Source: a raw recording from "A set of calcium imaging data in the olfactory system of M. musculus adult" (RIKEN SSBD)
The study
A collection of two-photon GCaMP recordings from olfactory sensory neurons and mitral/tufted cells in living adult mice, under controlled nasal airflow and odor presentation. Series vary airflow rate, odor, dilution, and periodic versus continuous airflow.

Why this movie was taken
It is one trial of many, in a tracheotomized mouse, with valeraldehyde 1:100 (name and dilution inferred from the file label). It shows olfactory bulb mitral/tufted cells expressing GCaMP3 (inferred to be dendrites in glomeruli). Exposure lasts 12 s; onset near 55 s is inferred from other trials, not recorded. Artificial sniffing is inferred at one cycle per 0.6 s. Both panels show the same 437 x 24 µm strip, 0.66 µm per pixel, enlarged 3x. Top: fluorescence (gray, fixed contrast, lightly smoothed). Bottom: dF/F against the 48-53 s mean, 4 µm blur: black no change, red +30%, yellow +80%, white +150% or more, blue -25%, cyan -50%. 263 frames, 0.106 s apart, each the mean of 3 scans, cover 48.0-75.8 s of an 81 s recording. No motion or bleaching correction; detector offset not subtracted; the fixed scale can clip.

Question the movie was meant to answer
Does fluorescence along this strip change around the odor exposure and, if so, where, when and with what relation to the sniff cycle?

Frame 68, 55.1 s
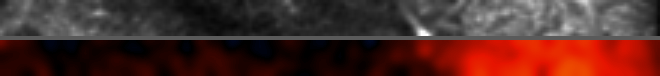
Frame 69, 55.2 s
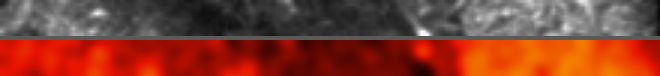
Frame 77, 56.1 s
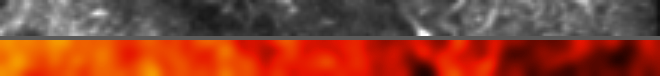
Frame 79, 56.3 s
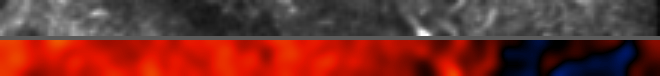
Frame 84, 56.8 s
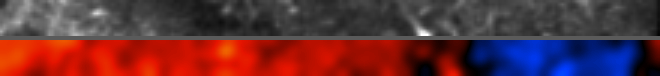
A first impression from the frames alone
One glomerular region goes on, off, then into a larger and sustained off-response within one trial. Seen: calcium rises to about 50% above baseline at the presumed odor onset, collapses within about 1.5 s to about 25% below with almost no sniff rhythm, stays there about 11 s, then from about 69 s climbs to sniff pulses of 40-80% that do not decay by the last frame. The same fine dendrites dim and brighten in place. Inference: a brief on-response, silence during odor and maximal drive afterwards is what a very sensitive glomerulus would do if a high dose blocked its axons or triggered strong glomerular inhibition, and dilution during washout then returned the odor to its effective range. Post-inhibitory rebound would usually fade within seconds, so a plateau of at least 4 s is unexpected for it. The background does not mention off-responses.

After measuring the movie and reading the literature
Smell silences one glomerulus, which then overshoots
In one trial in one mouse, a patch of smell-relay dendrites that already pulsed with each artificial sniff flared for about a second when an odor apparently arrived, lost its pulsing for about 11 seconds, and then pulsed about twice as strongly as before for the last several seconds filmed.

This is one patch in one trial. No odor sensor, input imaging, dilution series, blank or repeat could be consulted, so the cause is untested. The one test possible here, sniff phase, did not favour the residual-odor reading.

The observation itself is confirmed. A patch about 96 um wide, with the texture of fine glomerular dendrites, rises to about +50% at 55.2-55.8 s, crosses baseline at 56.4 s, sits at -24% from 58 to 67 s, starts up at 68.3 s, and from 71.4 s swings between about +37% and +79%. Counted by sniff, 15 of 15 odor windows fall below every one of 11 pre-odor windows, and 7 of 7 late windows exceed all of those and the onset mean. The gray panel gives the same order. Lateral shifts reach 0.66 um, correcting my earlier figure, and neighbours change in the opposite direction. Averaging, offset and baseline choice cannot make that order. Scattered light may add to the onset flare, and the excerpt ends too early to show decay.

The first reader missed that the patch already pulsed with every artificial sniff. That rhythm falls to 9% and returns at 219%. Loss is greatest where the rhythm had been strongest, even after removing brightness (partial r = -0.77; the uncorrected -0.93 was inflated). The silence therefore looks like loss of ongoing sniff-driven activity. The late gain follows that map more weakly (partial r = 0.44), and barely follows fractional loss.

The rise begins 1.1 s after the neighbour's half-decay, which suggests odor end as trigger. General airflow increase is unlikely, since the left region's rhythm shrinks.

A sensitive glomerulus pushed past its range and re-excited in washout fits best (45%): excitation comes first, and sensory neurons can be cut to a few onset spikes at high dose. Inhibition and release (30%) and receptor block with sensory rebound (17%) remain open. The late rhythm keeps nearly its earlier phase relative to the left region (46 versus 36 degrees, p = 0.056), which the last rival also allows.

Nearest opened paper: PMC8059884, with adapting, suppressive and biphasic glomeruli and weaker inhalation coupling at high concentration. What is left as new is the sustained, sniff-locked off-plateau above the on-response in a glomerulus silenced by the odor. The probable source paper was not readable and may plot it.

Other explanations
R1, about 30%: inhibition of the output cells during odor, then release with rebound or a network after-response. FOR: neighbours are active throughout the suppression and their decline precedes the rise. AGAINST: a flat plateau of at least 4 s at 2.2x the earlier sniff amplitude is long for intrinsic rebound (established knowledge, untested here). Not excluded.
R2, about 17%: the odor blocks this receptor (antagonist or inverse agonist), with sensory rebound amplifying airflow-driven input afterwards. FOR: the loss follows the airflow-driven component beyond brightness (partial r = -0.77), and sniff phase hardly changes. AGAINST: excitation comes first. Not excluded.
R3, about 5%: a second delivery, contaminant or flow change near 68 s. FOR: valve times are not recorded. AGAINST: sniff frequency is unchanged and the left region's sniff amplitude falls from 0.0133 to 0.0061, so a general gain increase is unlikely. An odor exciting only this glomerulus remains possible.
R4, about 3%: motion, focus or display. AGAINST: lateral shift <=0.66 um against a 96-um patch; adjacent structure r = 0.94-0.98 between periods; texture before and late r = 0.92; clipping <=0.7% of gray pixels. FOR: texture falls to r = 0.74 during odor, and depth shift cannot be measured directly.
Could processing have made it? Averaging 3 scans blurs within about 0.1 s and cannot invert or enlarge a response. Choice of the 48-53 s baseline sets zero but not the order floor < before < onset < late. Un-subtracted offset changes percentages, not order. A single plane and summed neuropil may mix cells or scattered light from neighbours, especially in the onset flare and the weak odor-time rhythm. The excerpt stops at 75.8 s, so "no decay" may reflect truncation.

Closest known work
NEAREST OPENED: PMC8059884 (passages), glutamate and calcium imaging of mouse mitral/tufted dendrites. Same: transient, adapting, suppressive and biphasic glomeruli, and prolonged increases returning slowly after odor; higher concentration increases adaptation, reduces inhalation coupling, and the most sensitive glomerulus adapts more. Left as new: loss of a pre-existing sniff rhythm followed by a sustained sniff-locked off-plateau above the on-response; not in the passages read.
PMC11908152 (passages opened): mitral/tufted glomeruli that rise then fall with concentration, linked to sensitivity and modelled by inhibition. Differs: described as a smaller response during odor, not rapid adaptation; no on-silence-off sequence in passages read.
PMC8369031 (review, passages opened): few onset spikes at high dose; axon calcium mostly tonic, Lecoq 2009 the exception. Lecoq 2009 (PMC6666444) could not be opened.
PMC6397952 (passages opened): mitral/tufted spiking selective for concentration decrements, likened to OFF cells; sniff-scale steps.
PMC3578271 (passages opened): transient OFF calcium responses in juxtaglomerular cells, not sustained glomerular dendrites.
PMC4585128 (passages opened): glomerular responses reduced for minutes after 30 s odor; opposite direction.
PMC13116878 (passages opened): airflow-driven basal glomerular activity that permits graded decreases.
Recalled, not readable: Patterson et al. 2013 on post-odor persistence.

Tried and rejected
Results against my reading:
- Brightness confound: my first r = -0.92 between pre-odor sniff amplitude and odor loss was inflated by brightness. With baseline removed it is -0.77; as fractions of baseline, -0.73. For late sniff amplitude 0.79 falls to 0.44 (n = 576 blurred blocks).
- Fractional odor loss barely predicts fractional late gain (r = -0.22), and on-response and late maps do not match (r = 0.05), so identical recruitment is not claimed.
- Sniff phase: relative shift about 10 deg, p = 0.056, does not support an odor-specific late response.
- Texture during odor correlates only 0.74 with baseline: most texture fades and a curved process stays visible.
- Registration scale error corrected: 0.66 um, not 0.22 um.
- Residual odor-time rhythm (0.0032) has phase 79-106 deg, near the bright left region's 77-87, so it may be scattered light.
Rejected causes: lateral motion, clipping, duplicated frames, changed sniff rate, general airflow gain increase.
Searches for rebound, depolarization block and off-responses gave no exact match.

